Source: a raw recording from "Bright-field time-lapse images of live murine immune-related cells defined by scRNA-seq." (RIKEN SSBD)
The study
The depositors filmed single live mouse cells, isolated them with an automated cell picker and profiled each by single-cell RNA sequencing, which gave its type. One set covers three cell lines (T cell, leukemia, hematopoietic progenitor), apparently imaged as a mixture (inferred from the file name); another covers primary blood cells.

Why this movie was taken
It is one of many recordings pairing a cell's appearance over time with its sequencing-defined type; it was not chosen for any event and may be uneventful. This cell was assigned to the leukemia line. No treatment, stimulus or control is recorded; medium, temperature and substrate are unknown. Single greyscale bright-field panel, one focal plane, Nikon Ti2-E, 20x objective. Brightness is optical contrast and depends on focus, not a reporter. 30 frames, 1 min apart, 0 to 29 min, none dropped or averaged. The 32 x 32 µm crop was enlarged 4x (0.08 µm per pixel as shown), so fine detail is limited. It appears re-centred on the cell in each frame (inferred), so travel across the dish cannot be read. Any other cell in view is of unknown type.

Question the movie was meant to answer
What do this cell's outline, surface and internal texture look like over 29 min, and do they change?

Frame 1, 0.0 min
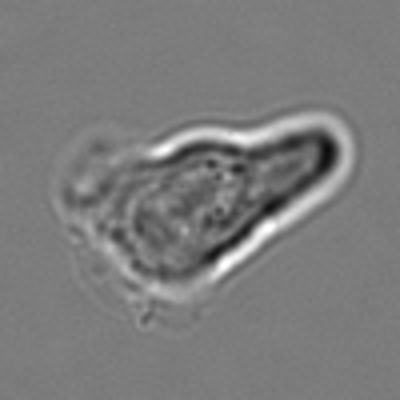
The subject is a single mouse leukemia-line cell, alive and already polarised. In motile leukocytes generally, Arp2/3-driven actin polymerisation pushes out thin protrusions at the front, while myosin II contracts the cortex behind and gathers the rear into a uropod; switching between these states reshapes a cell within minutes. The recording asks how far this cell's outline, surface and interior change over half an hour without any recorded stimulus, for pairing with its transcriptome-based identity.

The cell is now about 23 µm long and wedge-shaped. From its broad end it spreads very thin, low-contrast, ruffled sheets, probably lamellipodia flattened on the substrate, with a small knob or short projection at their margin. The opposite end narrows into a thick, smooth, blunt process whose strong optical edge suggests that it stands taller than the sheets, as a contracted uropod would. The large rounded territory in the cell body is probably the nucleus, and small dark granules, perhaps vesicles or lipid droplets, cluster between it and the narrow end, as organelles often do behind the nucleus in migrating leukocytes. This front-rear reading is a guess from shape alone: one frame cannot show direction. The continuous outline and lack of blebbing give no sign of cell death.

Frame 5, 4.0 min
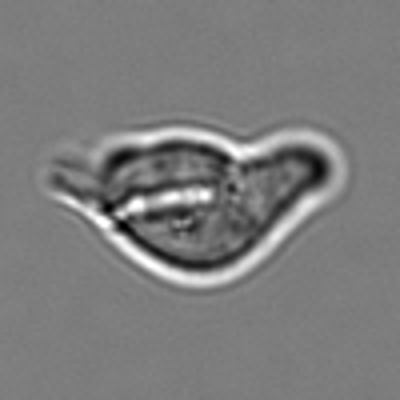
The cell is crawling with its changeable end in front, reshaping that end while keeping its long axis. Although each view is centred on the cell, the faint background pattern slides past it: the cell shifted less than 2 µm from 0 to 1 min, then, after an unreadable minute, about 17 µm per minute from 2 to 4 min, toward its narrow projection. Immune cells can exceed 10 µm/min (PMC11520405). By 1 min it had two lobes at that end, one with a thin ruffled fan and one blunt and smooth-edged. By 2 min the blunt lobe was gone, and only a narrow projection extended from a compact, spindle-shaped body. That projection was ruffled at 3 min and is a small pointed flap now. Competing actin-driven protrusions, with myosin contraction withdrawing the loser, would fit; because the projection leads, a trailing retraction remnant is unlikely.

The opposite process blended into a taper at 2 min but stood out again by 3 min, with granules still near its base, as expected of a trailing uropod.

Between 3 and 4 min, a sharp bright line appeared from a notch at the flap's base into the cell body. Its edge-like contrast suggests a deep surface fold or a cleft between two lobes, more than a new organelle; one focal plane cannot settle this.

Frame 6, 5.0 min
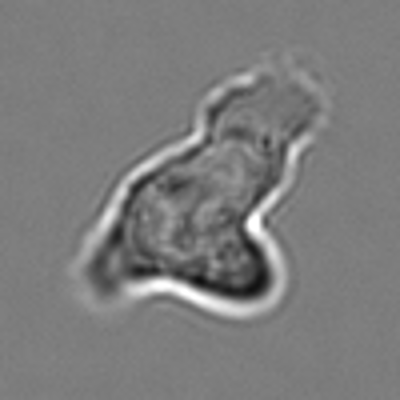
The cell has split its front within a minute and now has three extensions, as if its actin and myosin activity had been redistributed around the cortex. It also moved on by about 14 µm, veering from its earlier line. One end has spread into a broad lobe whose weak, ruffled margin suggests a thin, actin-rich lamellipodium, and a small faint flap stands at the far corner; both reach fresh ground. A blunt, strongly edged lobe packed with granules bulges to one side behind a sharp notch, on ground that the leading end held a minute ago.

That placement favours one reading: the granular lobe is the old rear, drawn up behind two competing fronts. The alternative, that the former blunt process flattened into the spreading lobe and reversed polarity, fits the travel less well, though one-minute sampling cannot trace which end is which.

The bright internal line is gone, which favours a transient fold or cleft that smoothed out or opened over a lasting organelle, although a focus change could contribute. The outline remains continuous, without the clustered blebs typical of apoptosis.

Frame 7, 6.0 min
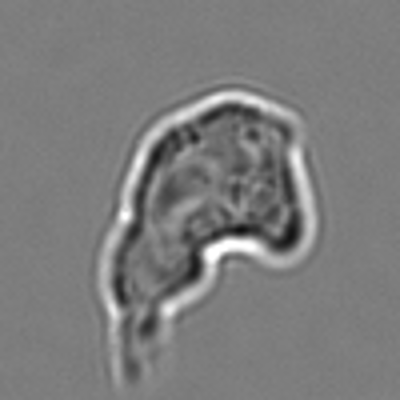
The cell has withdrawn one of its two fronts and extended the other, turning as it goes. It moved about 10 µm in the minute, toward the corner where the small flap lay. The thin, ruffled lobe of 5 min has been replaced by a smooth, blunt, strongly edged end, suggesting that its sheet was pulled back into thicker cytoplasm. From the flap's side the cell now has an extension at least 12 µm long, with a thick base and a narrow, faint tip close to the edge of the view. Actin assembly there, coupled to myosin-driven retraction opposite, would fit. Because the extension points the way the cell has just moved, an advancing protrusion is likelier than an adherent tail being stretched.

The granule-rich lobe persists on the same flank, now across a deep concave bay from the extension. Its contents make it the best landmark, and the extension's base looks smoother, as if most granules stay behind. The broad lobe of 5 min was at best a short-lived front; the cell is choosing a direction by competition between protrusions, with no sign yet of a settled axis.

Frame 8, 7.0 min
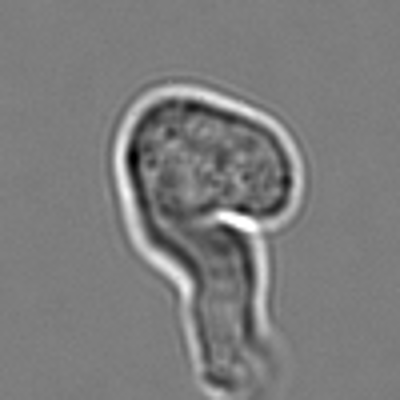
The cell has drawn its body into a compact, smooth ovoid about 13 by 10 µm and filled the extension into a thick, nearly parallel-sided column, while advancing about 11 µm in the column's direction. Rising cortical myosin tension would round off the corners seen at 6 min and could push cytoplasm into the extension, while actin assembly works at its tip, where a faint, ruffled flap fans to one side; the tip lies at the edge of the view, so the column may be longer than it looks. Thickening, ruffling and travel together make this the leading protrusion and argue against a stretched tail.

The deep bay has closed to a narrow, bright cleft as the granule-rich lobe and the extension's base came together. Seeing an open concavity become such a line supports my reading of the earlier internal line at 4 min as a fold or cleft.

Most granules remain in the body and the column is comparatively clear, as expected if organelles and probably the nucleus lag behind the protrusion. The nuclear boundary is no longer distinct, so its position is uncertain.

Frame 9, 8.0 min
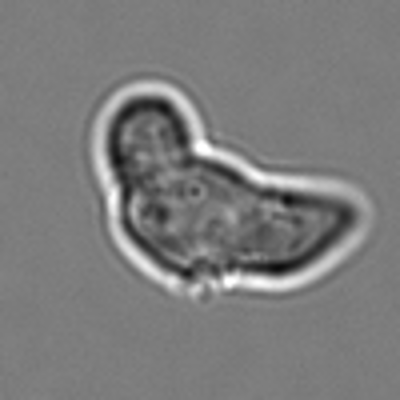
The cell has moved its body into the column and widened it, so the protrusion of 7 min became the new cell body. The cell advanced almost 9 µm in the minute, and its broad body now lies over the ground the column occupied, as leukocytes can do when cytoplasm flows into a leading protrusion. A small ruffled tuft, about 3 µm across, marks the margin close to where the column ended, perhaps the last of its protrusive tip.

One end now tapers into a smooth lobe with no visible thin sheet, reaching sideways onto new ground and so opening another possible direction. The other forms a rounded knob about 6-7 µm wide behind a constricted neck. It sits where the ovoid joined the column, at the trailing side, which favours a contracting uropod over a pressure-driven bulge, though one frame cannot settle it. The cleft is gone, further evidence that it was a surface fold. Granules are now spread through the body, weakening the granular lobe as a landmark. A single bulge and tuft, without widespread blebbing, do not suggest apoptosis.

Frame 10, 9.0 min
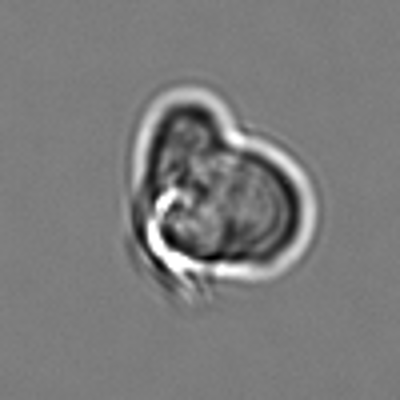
The cell has drawn itself up into the ground held by its tapering lobe, moving about 6 µm that way and shortening from roughly 21 to 15 µm in a minute. The body gathered forward while its trailing side came in, so the lobe filled more than it retracted. Since cell volume probably changes little this fast, a footprint about a quarter smaller implies a taller cell, as expected if cortical myosin tension rose and adhesion there was weak. A rounded knob persists beside its notch, so contraction was uneven; a lasting constriction favours a uropod-like lobe over a brief pressure bulge, though not decisively.

Along the flank from the knob's base to the former tuft, the cell now carries a narrow, faint, striated sheet outside a very bright curved edge that hooks into the body. This is probably an actin-rich ruffle or thin lamella beside a deep fold; as it faces ground the cell has just left, part of it may be membrane still being withdrawn.

Dark granules lie near the hook, while the broad lobe looks smoother and may hold the nucleus; arcs along its edge could be optical fringes. With no blebbing visible, this looks like contraction during movement more than cell death.

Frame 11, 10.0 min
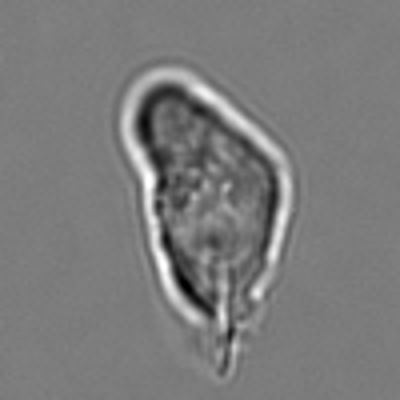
The cell has reversed its contraction and re-extended along one axis, its main body lengthening from about 15 to 20 µm in a minute while it advanced about 10 µm, partly sideways but toward the end opposite the knob. The knob remains as a smooth, strongly edged end, but its notch has flattened into a straight flank, with only a shallow dent on the other side. Relaxed cortical tension there, with cytoplasm pushed toward the opposite end, would fit.

That leading end now tapers into a narrow projection about 4-5 µm long, flanked by faint, thin sheets where the strong cell edge breaks. It arises on the side that bore the 9 min tuft, so that patch may have kept its protrusive actin. A bright line runs from the projection into the body, recalling the 4 min line. It may be a folded ruffle or membrane ridge; since the projection points ahead, a trailing retraction fibre is unlikely.

The hooked fold has vanished, while dark granules remain near its former site. Shape and travel now agree on a thin front opposite a uropod-like rear. Such rapid recovery makes the 9 min compaction a reversible episode within movement and argues against dying.

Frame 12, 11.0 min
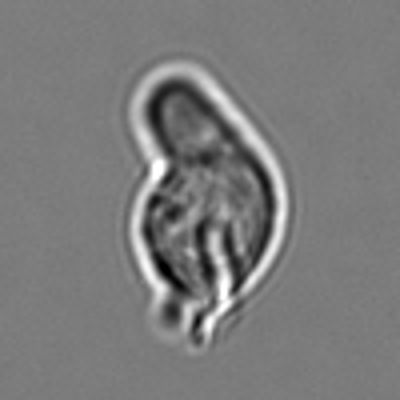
The cell has sped up and tightened again around the base of its knob: it travelled about 16 µm in the minute, nearly a body length, in the direction of its narrow projection. The 10 min dent on one flank has deepened into a notch about 2 µm deep, on the flank opposite the 9 min notch, and the body below has rounded outward. A local band of actin and myosin contracting at this neck, pushing cytoplasm forward, would explain both. Because the constriction changes flank while the knob keeps trailing, a uropod is more likely than one fixed crease. The knob looks smooth inside, while dark granules lie at its base and below the notch.

At the leading end, the thin sheets have mostly gone, the cell edge there has largely closed, and the narrow projection has shortened and bent beside a second short, blurred stub, perhaps lifted out of focus. The cell therefore advances without a broad spread lamella; its front looks folded or lifted, even as the whole cell moves on.

The internal line has become a broad, dark-flanked groove about 6 µm long, joining the cell edge and projection. That continuity supports a deepening surface fold or cleft between lobes and makes an internal organelle less likely.

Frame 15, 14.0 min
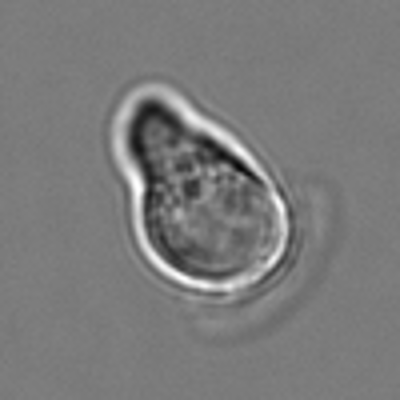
The cell has braked and replaced its narrow, folded leading end with one broad lamella. It ran on for another 17 µm from 11 to 12 min, slowed to about 6 µm by 13 min, and has shifted only about 2 µm since. At 12 min the knob drew out into a finger with a neck on both sides, and the bright line ran about 12 µm through the rounded body into a straight projection. By 13 min it had shifted toward one flank and lengthened. Now the line and its projection are gone, and a faint crescent reaches about 4 µm beyond the smooth, rounded end, probably a flat, actin-rich lamella.

A line continuing outside the body as a blade at the leading end weakens my cleft reading and a retraction fibre: it may have been an upright membrane sheet seen edge-on, which then folded down and spread as the cell stopped. Free-standing, sheet-like pseudopods of this kind occur in crawling HL-60 cells (PMC5614560). Retraction followed by new Arp2/3-driven growth is equally possible at this sampling.

Granules gather between the shortened knob and a smoother rounded region, probably the nucleus. The order lamella, nucleus, granules, uropod-like knob matches migrating leukocytes, in which lysosomes collect toward the uropod (PMC8184920).

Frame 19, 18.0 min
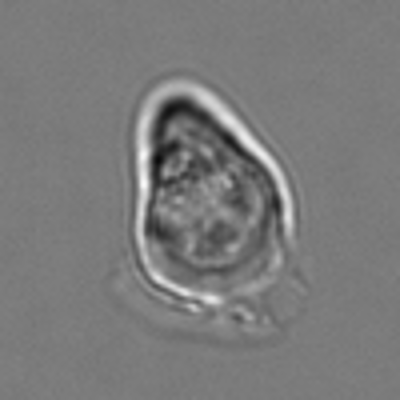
The cell has stopped travelling and is turning its front: since 14 min it has moved less than 2 µm net, although its protrusive end has stayed opposite the knob for about eight minutes. The thin lamella spread into a wide fan by 15 min, reaching about 5 µm and blurring the body edge, then narrowed to a crescent at 16 min. At 17 min a blunt lobe filled the flank beside it. The lobe is now gone, and the fan has swung round by some 70 degrees from its 15 min bearing to lie opposite the tapered end. Shifting Arp2/3-driven assembly along one broad front could produce this turn. In HL-60 cells such sheets are dispensable for three-dimensional locomotion but promote turning (PMC5614560), so spreading without advance is not contradictory.

Sharp lines at the fan's edges from 15 to 17 min, and small ruffles now, show that this sheet folds, which supports my upright-blade reading at 14 min.

The knob's neck has smoothed into a taper, probably as local contraction eased. A rounded, rimmed body about 9 µm wide, probably the nucleus, lies behind a clear strip of cytoplasm at the front; a focus change may have sharpened its rim. Granules remain mostly rearward.

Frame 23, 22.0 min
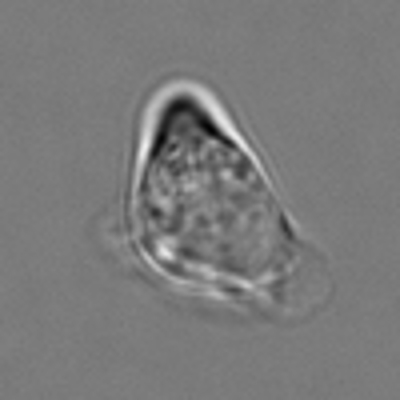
The cell is holding its ground, about 2 µm net movement since 18 min, while both ends go through a cycle of extension and collapse along an axis now about twelve minutes old. The fan became a broad, ruffled sheet at 19 min. By 20 min the step between rear and body had sharpened into a neck, although the rear itself hardly narrowed, and the cell had stretched to about 27 µm, sheet included, behind one rounded lamella at one corner. Arp2/3-driven growth ahead of a tensed, myosin II-rich rear would fit.

By 21 min the lamella had crumpled into short, high-contrast ruffles and the cell had shortened, suggesting lost adhesion or actin support. Regrowth followed within a minute: thin sheets now flank both corners of the broad end, the larger at the corner that bore the 20 min lamella, so that site may have kept an advantage over a weaker competitor.

Bright lines just inside the front are probably folded ruffles, though trapped fluid vesicles (macropinosomes) are possible. The nuclear rim, clear through 20 min, has faded, perhaps through body flattening or a focus change. The uropod-like end remains thick; its neck is again a taper.

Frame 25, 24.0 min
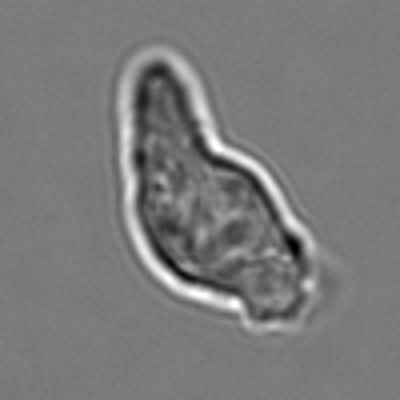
The cell has settled the contest between its two protrusive corners and moved off toward the winner: after ten minutes with little over 3 µm of net travel, it advanced 6-7 µm in the last minute. By 23 min the smaller sheet was gone, the body had rounded, and a two-sided neck separated it from a finger-like rear about 5 µm wide, as expected if myosin II tightened a cortical band there. The favoured corner held a narrow blade about 5 µm long with a faint sheet beside it. Blade and sheet at one leading site support my reading of such lines as folded lamella and make a retraction fibre unlikely.

Now a blunt, angular lobe about 5 µm wide fills that corner, leaving only a faint haze outside. The cell measures about 24 µm. Its neck has smoothed on one flank, but the rear has stayed about as narrow and has lengthened, so its contraction probably persists. Cytoplasm squeezed forward could have filled the lobe, with actin assembly shaping its edge; the crumpled line at its base is probably a fold. The stronger outline suggests a taller cell, unless focus shifted. The axis has now lasted about fourteen minutes.

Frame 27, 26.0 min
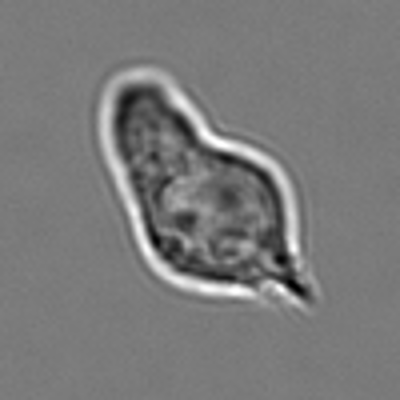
The cell is travelling fast again, roughly 14-17 µm in each of the last two minutes toward its protrusive end, while that end ran another quick cycle of spreading and collapse; the axis is now about sixteen minutes old. By 25 min the blunt lobe had opened into a broad, low-contrast front with a faint sheet about 3 µm beyond it, as expected if Arp2/3-driven assembly flattened it, while the rear neck smoothed into a taper. Within the next minute the sheet disappeared, the body rounded up and a notch returned on one flank. The front is now a dark, narrow spike about 5 µm long, probably the folded sheet; since it leads, a retraction fibre is unlikely. The rear is no narrower than at 25 min, so this neck comes from the body widening in front of it; cortical tension rounding the body could do that without a separate constriction.

A ring about 5 µm wide appeared behind the front at 25 min and is gone now; a macropinosome or part of the nuclear edge could explain it. A clearer region about 9 µm across, with dark spots that may be nucleoli, probably marks the nucleus. Granules still lie mostly in the rear lobe and along one flank.

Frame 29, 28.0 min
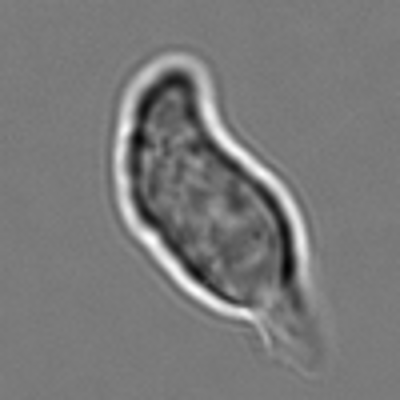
The cell has kept running, roughly 13-17 µm per minute along its axis for two more minutes, through another collapse and spread of its front; the axis has now lasted about eighteen minutes. At 27 min the front stayed contracted: its spike had become two short prongs with bright folds at their base, while the notch in front of the rear remained. Within the next minute the cell stretched from about 23 to 28 µm. A faint, streaked sheet now reaches roughly 6 µm from the spike's former place on the cell, and the body behind it is slimmer. Relaxing cortical tension, cytoplasm flowing forward and Arp2/3-driven assembly unfolding the front would fit. Because the cell moved on while its front was only a spike, a spread lamella is not needed for its advance.

Regrowth at this site strengthens my folded-sheet reading of the spike, though the fine line at the sheet's corner could be a curled edge or a stretched fibre.

The neck has opened into a long, shallow curve on one flank, and the rear remains thick and smooth. The clearer nuclear region is no longer distinct, probably because the body changed shape or focus shifted.

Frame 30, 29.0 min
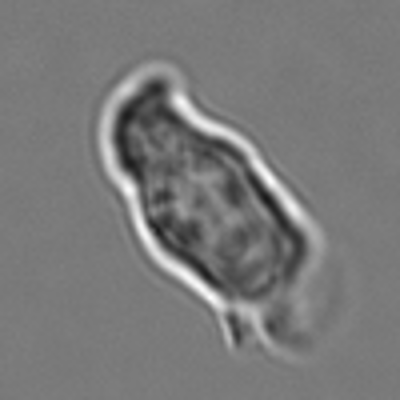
The cell has kept its front open but rearranged it, as its rear begins to tighten slightly. The streaked sheet has become a faint, wider fan reaching about 4 µm past one front corner, bounded by a long curved line, with a separate prong about 3 µm long beside it. Arp2/3-driven growth favouring that corner, while the other side folds or withdraws, would fit; the prong could also be a strand of membrane left by the shrinking side. Travel over this last minute cannot be read with confidence.

Shallow indentations on both flanks now form a waist behind the body, less than 1 µm narrower than a minute ago, suggesting weak renewed myosin II constriction. Because the sheet persists, the neck need not accompany whole-cell rounding.

A curved inner rim along the front and one flank is probably the nuclear edge, close behind the fan, though optical fringes could contribute.

The axis has lasted about nineteen minutes. Over the recording, the cell went from turning between competing protrusions to one durable axis, along which it ran, halted with a spread lamella and ran again. It stayed intact without clustered blebbing.

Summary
This leukemia-line cell continually remodels its actin cortex and crawls. In leukocytes generally, Arp2/3-driven assembly extends thin sheets while myosin II contracts the rear; here both are inferred from shape. Although each view is centred on the cell, the faint background pattern shows its travel in most minutes. It moved about 17 µm per minute behind a narrow projection from 2 to 4 min, then turned as protrusions competed: a thin lobe lost at 5–6 min, and a column became the new body at 7–8 min. At 9 min it compacted to about 15 µm while still moving, then re-extended to about 20 µm at 10 min. A knob left at the trailing side at 8 min became a repeatedly notched, uropod-like end, and from 10 min the protrusive end stayed opposite it to 29 min. Along this axis the cell ran 16–17 µm per minute until 12 min, halted from 13 to 23 min with just over 3 µm net movement while a broad lamella spread, turned and folded, then ran again at roughly 13–17 µm per minute from 24 to 28 min. Granules usually lay toward the rear, with the probable nucleus nearer the front. Movement followed the cell's own changing front, as in crawling, though a contribution from drift cannot be excluded.

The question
The movie answers clearly for outline, and partly for surface and interior. The outline changes between most minutes: wedge (0 min), ovoid with column (7 min), knobbed body with an internal bright groove (11 min), broad-fronted cone (22 min) and waisted spindle with fan and prong (29 min). The surface alternates between smooth, strongly edged cortex and faint, ruffled sheets, with transient folds and no clustered blebbing. Interior texture stays granular, but granules shift, and the nuclear boundary comes and goes (rimmed at 18 min, indistinct at 22 min). One focal plane cannot separate internal rearrangement from focus change. One cell cannot show which features characterise the leukemia line.

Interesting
1. The cell may alternate between running and spreading. It ran with narrow or folded fronts at 2–4, 10–12 and 26–27 min, and stayed put while a broad lamella spread from 14 to 22 min, though thin sheets were also present during the late run (25, 28 min). In HL-60 cells, Arp2/3-dependent sheets are dispensable for three-dimensional locomotion but promote turning (PMC5614560), so here a spread sheet might brake or steer. Confidence: moderate for the switch, low for its cause. Test: film many cells with fixed landmarks and an adhesion reporter, with and without Arp2/3 inhibition.

2. Rear constriction is real but irregular. From 11 min the uropod-like end stayed about 5–7 µm wide, and some necks (26 min) came from the body rounding in front of it. The movie does not support a regular contractile oscillator. Confidence: moderate, limited by one-minute sampling. Test: film every few seconds with myosin II and RhoA reporters and compare rear width with speed.

3. Bright lines near the front may be membrane sheets standing edge-on. Lines ran into blades outside the body at 10–13 min; these led the moving cell, which argues against trailing retraction fibres, and sheets later spread from the same end. Such folds could store membrane for respreading or form macropinosomes. Confidence: moderate for folds, low for function. Test: three-dimensional membrane imaging with fluorescent dextran uptake.

